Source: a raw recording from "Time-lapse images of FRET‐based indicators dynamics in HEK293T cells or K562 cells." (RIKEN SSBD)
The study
Clustered protocadherins are cell-surface adhesion proteins involved in neuronal self-recognition. The collection tests FRET indicators of protocadherin binding between cells, comparing original with optimized linkers and matched with mismatched pairs.

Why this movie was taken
It is one of several recordings of the matched, optimized-linker pair. Two separately transfected live HEK293T populations were mixed and imaged 24 h later: one expresses mouse protocadherin γB2 with mTurquoise2 (donor) in EC1, the other γB2 with Venus (acceptor) in EC5. Both lack the intracellular domain. Top, cyan: donor, excited at 405 nm. Bottom, yellow: acceptor excited directly at 515 nm, not a FRET channel. Both panels show the same 27.6 x 7.2 µm field of a cell-cell contact, one confocal plane, 0.046 µm per pixel. 60 frames, about 1.03 s apart, 0 to 60.8 s. Between frames 10 (9.2 s) and 11 (10.3 s) a brief 515 nm pulse was aimed at an undrawn circle 2.8 µm wide, about 36% from the left and 35% from the top of each panel, to bleach Venus. In this assay donor brightening there would indicate FRET. Lightly smoothed and enlarged 3x (raw pixel 0.138 µm); fixed contrast per channel, no drift or fading correction; brightest acceptor pixels saturate. Imaging temperature unknown.

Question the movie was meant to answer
Does donor brightness at the contact change when the acceptor is targeted for bleaching, and if so where and for how long?

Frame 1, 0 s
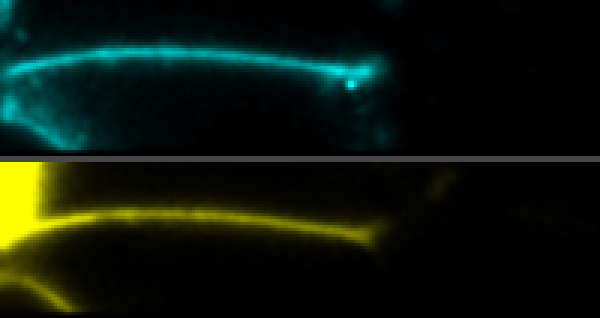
The two HEK293T populations meet here along a matched protocadherin γB2 contact, and both fusion proteins are concentrated in the same gently curved junction, about 17 µm long. Structural work shows clustered protocadherins binding across the gap antiparallel through EC1-EC4, with cis pairs extending this into a lattice. A donor in EC1 should therefore sit near the partner's EC5, where Venus is, allowing energy transfer that dims mTurquoise2. Without their intracellular domains, adhesion rests on the extracellular and transmembrane parts.

The unbound membranes hint at which cell is which. Faint Venus membrane runs up and away from the junction's free end, while sparse donor signal and a bright punctum, perhaps a vesicle, lie below it. The acceptor cell is thus probably above and the donor cell below. Signal far stronger at the junction than on these free edges fits trapping by trans binding. A second shared border lies at the lower left; the saturated Venus mass above it may be an intracellular pool or a strongly expressing region.

This is the resting state: donor and acceptor are continuous through the target near mid-junction. Overlap shows shared location, not FRET. Bleaching Venus there will test whether bound donors were quenched, and recovery will show how readily γB2 exchanges.

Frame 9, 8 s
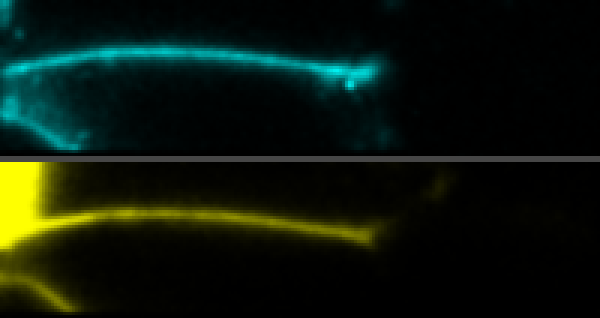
The γB2 junction holds steady through this last stretch before the pulse. Donor and Venus keep the same curve, length and free end, and both stay continuous through the target. mTurquoise2 stays level apart from flicker of about 2%, while Venus fades by roughly 5% all along the junction, as expected from repeated imaging rather than loss from the contact. That gives a usable baseline for donor brightness. It does not mean the molecules are fixed: balanced exchange of γB2 would look identical, and only bleaching can reveal it.

The only restless part is inside the wedge between the main junction and the lower border, where faint donor haze and small puncta shift from second to second. These are probably secretory or endocytic compartments carrying γB2-mTurquoise2, though out-of-focus membrane could contribute. The wedge has almost no Venus, which strengthens the reading that the donor cell lies below the main junction and suggests the second border is another contact of that same cell. The bright donor punctum stays beside the free end throughout, so it is not moving freely on this timescale.

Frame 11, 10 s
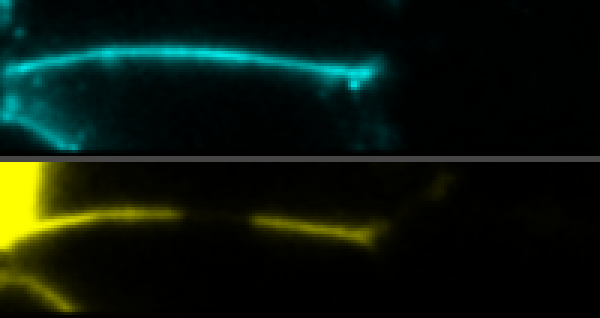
Destroying Venus releases the donors it had been quenching. The acceptor cell's γB2 loses about 90% of its fluorescence at the target, leaving a gap about 3.6 µm wide at half depth, while mTurquoise2 along the same stretch brightens at once by about a third. The rise follows the gap and falls to a few per cent beyond its edges. This is the dequenching expected if the partner's EC5 lay within a few nanometres of donor EC1, as antiparallel trans binding predicts, with about a quarter of donor energy having gone to Venus. Because donor and acceptor came from different cells, the transfer most likely crosses the contact, though crowding could contribute.

Strong yellow excitation can also brighten cyan proteins by 10-15% or leave a cyan-emitting YFP product (PMC3072413). Contacts with the original linkers, bleached as deeply, rose only 16-18% at this moment. Donor photoactivation therefore cannot account for most of the rise; a Venus product is limited less tightly.

The adhesion appears intact: the donor line is continuous and its curve unchanged, so γB2 has lost acceptor fluorescence rather than left. The gap's edges are about 1.3 µm across, which sets the starting profile for judging exchange.

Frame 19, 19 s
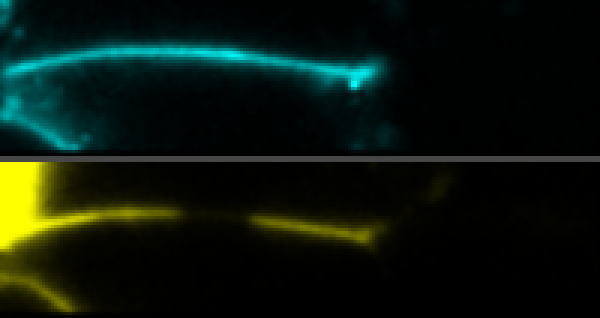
The bleached and unbleached γB2 barely mix over these 9 s, so the junction behaves as a nearly immobile assembly. The Venus gap is still about 3.6 µm wide at half depth, with edges no broader than just after the pulse. Signal inside it recovers by only about 3% of the original level, mostly in the first few seconds, so either a very small mobile fraction exists or some Venus returned from a dark state. In HEK293 cells, LI-cadherin diffuses at 0.42 µm²/s when free and still 0.12 µm²/s when trapped by trans binding (PMC3478510), which would have blurred these edges by more than a micron. Trans binding alone therefore need not immobilize a cadherin; for γB2, cis packing into a lattice is the likely extra restraint, since the missing intracellular domain rules out anchoring through it.

The donors at the target stay about 35-40% brighter than before the pulse, with only small fluctuations on top. That fits mTurquoise2 still paired with bleached partners: exchange for intact Venus would restore quenching. A stable cyan-emitting Venus product would also persist, so duration alone does not exclude it.

Inside the donor cell's wedge, faint haze and puncta keep shifting, so the cell interior remains active while the contact stays fixed.

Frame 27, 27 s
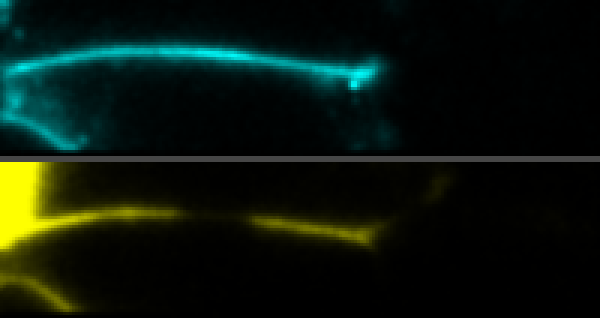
The γB2 junction stays locked in its post-bleach state, about 17 s after the pulse. The Venus gap in the acceptor cell's membrane is still about 3.6 µm wide at half depth with edges as steep as before, so any mixing along the contact has moved molecules less than a few tenths of a micron. That puts effective diffusion probably below 0.01 µm²/s, well under typical free membrane proteins. After the small early gain, the gap's centre has not filled further, so delivery from the acceptor cell's interior is also negligible on this timescale.

mTurquoise2 remains bright along the bleached stretch without spreading beyond flicker, as expected if dequenched donors stay paired with the same dark partners. Slow trans unbinding would look the same if cis packing kept released molecules in place.

Inside the donor cell's wedge, a rounded compartment near the apex and a punctum by the lower border only jiggle locally, suggesting tethered or crowded vesicles rather than long-range transport.

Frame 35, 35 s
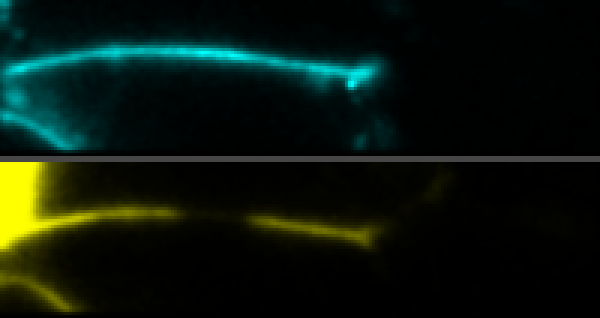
The γB2 contact is still locked about 25 s after the pulse. The gap in the acceptor cell's Venus stays near 3.6 µm wide with edges no broader, and the trace of signal inside it has not grown beyond the first few seconds' gain of about 3%. Unbound acceptor γB2 should diffuse in within seconds, so such a mobile fraction can be only a few per cent. Nearly all the γB2 here therefore seems held, probably by trans bonds reinforced by cis packing. Venus outside the gap has faded by about 14%, mainly from imaging.

mTurquoise2 stays about 40% above its starting level along the bleached stretch, so there is no sign that intact acceptors are restoring quenching.

The donor cell's interior remains restless. The rounded compartment near the wedge apex looks compact, then more diffuse, probably shifting through the focal plane, and the knob by the lower border becomes less distinct. A small donor bulge forms under the main junction at about 28 s and stays, perhaps a vesicle or fold near the membrane. Toward the free end, a patch of donor haze under the junction slowly brightens outside the bleached stretch, so dequenching at the target is not its cause.

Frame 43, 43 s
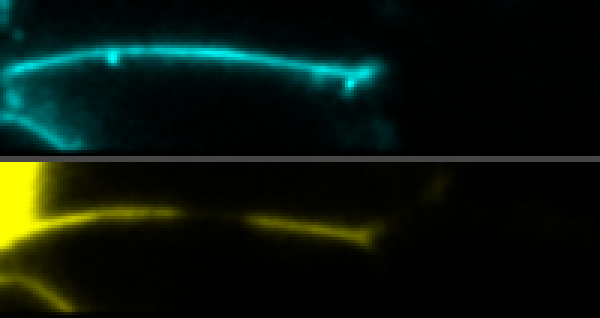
The donor cell's membrane traffic now becomes visible against the contact. A compact mTurquoise2 punctum emerges on the donor side of the junction at about 40 s, doubling in contrast within a second where a faint bulge had sat since about 28 s, and brightens further by 43 s. It lies about 3 µm outside the bleached stretch, so dequenching there cannot explain it. It has no visible Venus counterpart, arguing against the donor cell swallowing both partners together. It is probably a vesicle carrying unpaired γB2, either arriving at the membrane or moving into focus; its signal has not spread along the junction, so fusion is not shown.

Near the free end, a fainter donor punctum climbs nearly 2 µm between 35 and 39 s, at up to about 0.8 µm/s, then pauses and closes on the bright punctum there by 42-43 s. That speed and stop-start course suit motor-driven transport.

The adhesion ignores this activity: the Venus gap remains unfilled with unbroadened edges about 33 s after the pulse, and donors across it stay bright.

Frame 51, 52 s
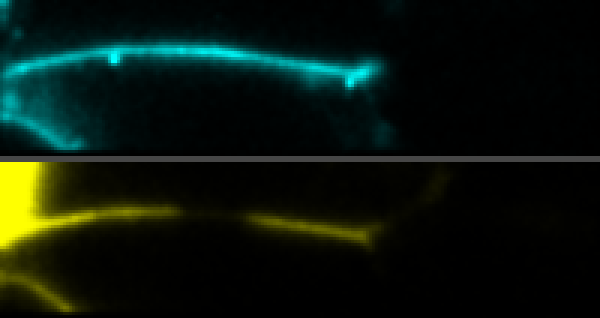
The donor cell's new vesicle-like punctum now behaves as if docked. It has stayed within about 0.1 µm of the same spot under the junction for roughly 9 s, without dimming or spreading. Full fusion would probably have released its mTurquoise2 cargo into the membrane, so a tethered vesicle or a small membrane invagination fits better, although trapping by trans binding could also keep delivered γB2 local. At the free end, the punctum that climbed there is no longer separate: the short tail it made below the bright punctum shrinks away by about 46 s, while the bright one stays put. Merging or movement out of focus could explain this.

Between the gap and the free end, donor signal on and just under the junction keeps rising, now about a third above its start, although Venus there only fades as it does elsewhere. The donor cell is probably bringing more γB2-bearing membrane to that place, or into focus.

The bound assembly does not visibly exchange. About 42 s after the pulse, the acceptor cell's Venus gap is still about 3.6 µm wide with edges no broader, lowering the likely limit on lateral diffusion to a few thousandths of a µm²/s. Donors along it remain bright, so requenching by intact partners is still not detectable.

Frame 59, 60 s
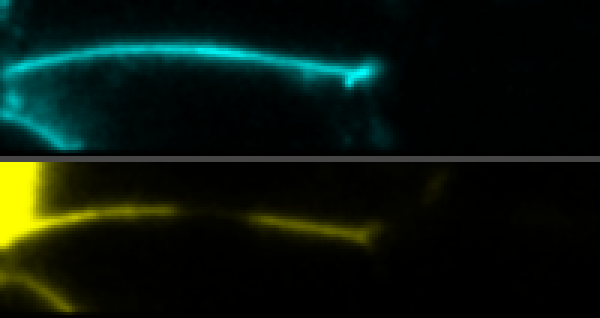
The donor cell's docked punctum leaves the contact, while the γB2 assembly keeps its bleached pattern. After about 12 s in place, the punctum loses contrast and shifts about 0.1 µm toward the junction at 53 s, is a faint trace at 54 s and is gone by 55 s, with no visible retreat into the cytoplasm. Its signal briefly broadens on the junction line, which would suit a vesicle fusing or an invagination flattening. But the donor total over several microns around it then falls to baseline instead of spreading along the line, so departure from the focal plane fits at least as well. The punctum at the free end stays put.

About 50 s after the pulse, the acceptor cell's Venus gap is still near 3.6 µm wide and essentially unfilled, and donors along it remain about 40% above their starting level. The rise at the target is as expected for dequenched donors held opposite dark partners in a nearly immobile adhesion. A second, slower donor increase persists nearer the free end, where Venus was not bleached by the pulse, so it reflects local donor material rather than the dequenching. A stable cyan-emitting Venus product is still not excluded; a bleached acceptor-only contact would test that.

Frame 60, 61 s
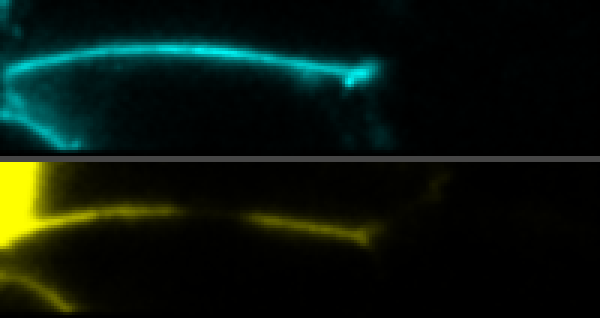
The γB2 contact ends the recording as it has stood since the pulse, with no change beyond flicker in this last second. The acceptor cell's Venus gap is still about 3.6 µm wide at half depth, its edges no broader than at the start, and donors along it are about 40% brighter than before the pulse, with no sign of decline. For the movie's question, the donor rise that began with the pulse is thus local to the target and lasts at least 50 s. It is best explained by lost FRET across a nearly immobile trans assembly, though how long γB2 takes to exchange lies beyond this recording.

In the donor cell, haze and the compartment near the wedge apex shift again, probably by local jiggling or a focus change. Where the punctum had seemed docked, only diffuse donor haze lies under the junction, so nothing there shows whether its cargo joined the membrane or left the focal plane.

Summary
Two HEK293T cells adhere through matched protocadherin γB2, which both concentrate along a curved junction about 17 µm long. Structural work supports antiparallel EC1-EC4 binding (PMC5106212, PMC8901172), placing mTurquoise2 in EC1 near the partner's Venus in EC5. From 0 to 9 s donors were steady and Venus faded by about 5%. The pulse removed about 90% of Venus over 3.6 µm (half depth), and donors there brightened by about a third at once while the adhesion stayed intact. To 61 s the gap neither narrowed measurably nor blurred; an early refill of about 3% was the only recovery. Trans bonds, probably reinforced by cis packing, could hold γB2 without intracellular domains. Meanwhile the donor cell's haze and puncta kept moving. One mTurquoise2 punctum emerged under the junction at about 40 s, stayed about 12 s, and was gone by 55 s; another climbed nearly 2 µm to the free end between 35 and 39 s. Donor signal between gap and free end also rose slowly.

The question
Yes: mTurquoise2 rises where Venus is lost, by about 34% at 10 s and about 40% from 20 s to the end, at least 50 s, without decline. The donor flank away from the free end stays level within a few per cent. A separate, gradual rise of up to 40% about 2 µm beyond the gap toward the free end coincides with donor haze there and is not the pulse response. Lost FRET across the contact is the best explanation, with an apparent efficiency of 26-29%. Three other matched, optimized contacts rose by 37-69% in the seconds after the pulse; two with original linkers rose by only 17-19% despite similar bleaching. This linker dependence excludes donor photoactivation as the main cause. A cyan-emitting Venus product is not excluded, because Venus-to-donor ratios differ between cells; a bleached acceptor-only contact would settle it.

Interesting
First, γB2 lacking its intracellular domain barely moves. The gap's edges did not broaden, which puts lateral diffusion below about 0.001 µm²/s, against 0.12 µm²/s for trans-bound LI-cadherin in HEK293 cells (PMC3478510). Both gap edges shifted slightly the same way as the free end and other structures, so this was drift, not creep. I am confident of low mobility, less so of a lattice as its cause. Test with recordings of many minutes, cis-interface mutants, and bleaching of unbound membrane.

Second, the donor-only punctum beside the contact could be a tethered vesicle or membrane fold carrying unpaired γB2. Its presence is clear; its fate is not, since its signal vanished rather than spread along the junction, which suits focus loss at least as well as fusion. Test with a pH-sensitive tag, vesicle markers and fast z-stacks.

Third, mid-junction bows toward the acceptor cell by about 0.1 µm in both markers, while the lower border does not follow, so simple field drift does not explain it. The linked membranes may move together under cell tension. Confidence is moderate in the shift and low in its cause, since tilt or focus could contribute. Test with fiducial beads and actomyosin inhibition.

